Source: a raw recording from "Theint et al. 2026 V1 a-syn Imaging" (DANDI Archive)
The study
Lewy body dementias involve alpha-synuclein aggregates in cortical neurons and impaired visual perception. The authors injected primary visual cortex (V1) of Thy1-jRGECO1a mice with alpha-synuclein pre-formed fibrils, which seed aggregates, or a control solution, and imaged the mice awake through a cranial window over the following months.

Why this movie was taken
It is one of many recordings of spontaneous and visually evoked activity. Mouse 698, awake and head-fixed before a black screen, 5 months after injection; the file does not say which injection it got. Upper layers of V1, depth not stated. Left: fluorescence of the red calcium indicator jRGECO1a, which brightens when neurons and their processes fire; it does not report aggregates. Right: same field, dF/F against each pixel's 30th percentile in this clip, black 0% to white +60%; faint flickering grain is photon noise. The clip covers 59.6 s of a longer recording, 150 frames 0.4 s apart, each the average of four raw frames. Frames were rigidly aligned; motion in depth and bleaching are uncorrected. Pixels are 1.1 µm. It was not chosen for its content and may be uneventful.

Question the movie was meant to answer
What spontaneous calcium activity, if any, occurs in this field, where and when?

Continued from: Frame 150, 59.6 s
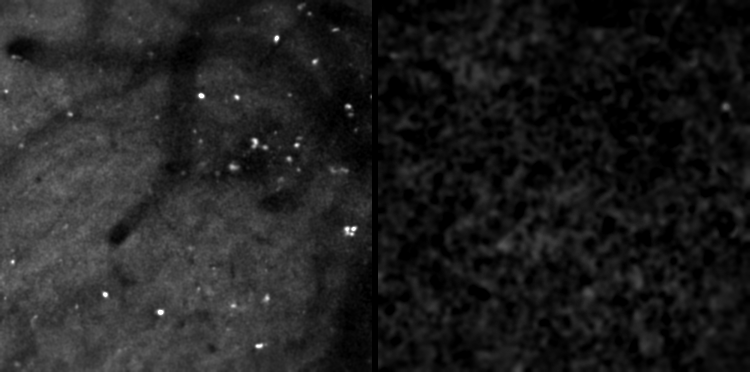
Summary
Upper-layer V1 neuropil, a felt of dendrites and axons, brightens when calcium enters active processes and binds jRGECO1a, then dims as pumps clear the ion. With a black screen, activity here must come from the circuit itself or from inputs not driven by the screen. Only one cell-like ring, about 14 µm across with a dark centre, stands out low in the field, so the plane is probably in or near layer 1.

Brief local events punctuated quieter stretches. A cluster of hotspots fired at 2.4 s and spread into a wider, staggered volley by 2.8 s; two of the same sites fired again at 17.6–18.0 s. Weaker volleys or small sources followed at 6.0, 10.0, 12.0, 22.0, 22.8–23.2, 25.6 and 31.2 s. A branching arbor lit at 36.4 s and again, more strongly, at 47.6 s, and was nearly silent by 48.0 s. An elongated source fired at 40.0 s. A single process fired at 44.8 s, and its bright end also at 6.0–6.8, 42.4 and 52.8 s. The ring brightened at 15.2, 22.0, 41.2 and 46.8 s. Small local sources continued to 57.2 s. Throughout, the whole field swung up and down by several percent.

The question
The movie answers the question largely. Spontaneous activity does occur: sparse events in fine processes, mostly lasting about a second or less, though a few near the lower edge lasted nearly two, and mostly in the neuropil below and to the right of the vessel trunk or near the lower edge. The clearest frames are 2.4–2.8, 17.6–18.0, 36.4, 40.0, 44.8 and 47.6 s, where sources extend off the stable puncta and several also appear in the fluorescence. Firing of a small cell body is probable at the ring, clearest at 41.2 s when the rest of the field was low.

The broad swings, such as the high at 23.2 s and the low at 21.2 s, are only partly resolved. Movement is visible as displaced puncta near the right margin at 6.0–6.8, 15.2–15.6, 22.0–23.2, 42.0–42.8, 49.2–49.6 and 56.4–57.6 s. Outside those moments the puncta and texture stay put while the neuropil changes, so shared neural activity is the likelier cause, although a small depth shift cannot be excluded. Other recordings in the dataset show broad swings at least as large. Nothing here shows the injection type or any aggregate.

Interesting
1. Many branches lit together at 47.6 s across about 140 µm, several of them matching branches lit at 36.4 s. This could be a dendritic or back-propagated spike in one pyramidal tuft, or several overlapping tufts; tuft-wide events are usual in layer 5 neurons of awake V1 [PMC6974354]. I am confident of the branching and that the branches recur, but unsure it is one cell. Sparse labelling with faster imaging of tuft and soma would test it.

2. Local sources sometimes preceded a wider halo (21.6–22.0, 22.8–23.2 and 46.4–47.2 s), but the 36.4 s volley had no visible precursor and the ring fired alone at 41.2 s. Local firing might help recruit the neuropil, or both might follow common input. Confidence is low, with few events and 0.4 s steps. Longer recordings, event-triggered averages against shuffled times, and focal optogenetic stimulation would test it.

3. The bright puncta persist throughout and cluster toward the right side. They are probably lipofuscin or lysosomal indicator, the latter known in Thy1-jRGECO1a mice [PMC6181368], and could reflect ageing, stress or indicator load. I am fairly sure they are not active processes, but unsure of their identity. Spectral imaging, then staining for LAMP1 and phosphorylated alpha-synuclein in both injection groups, would test it.

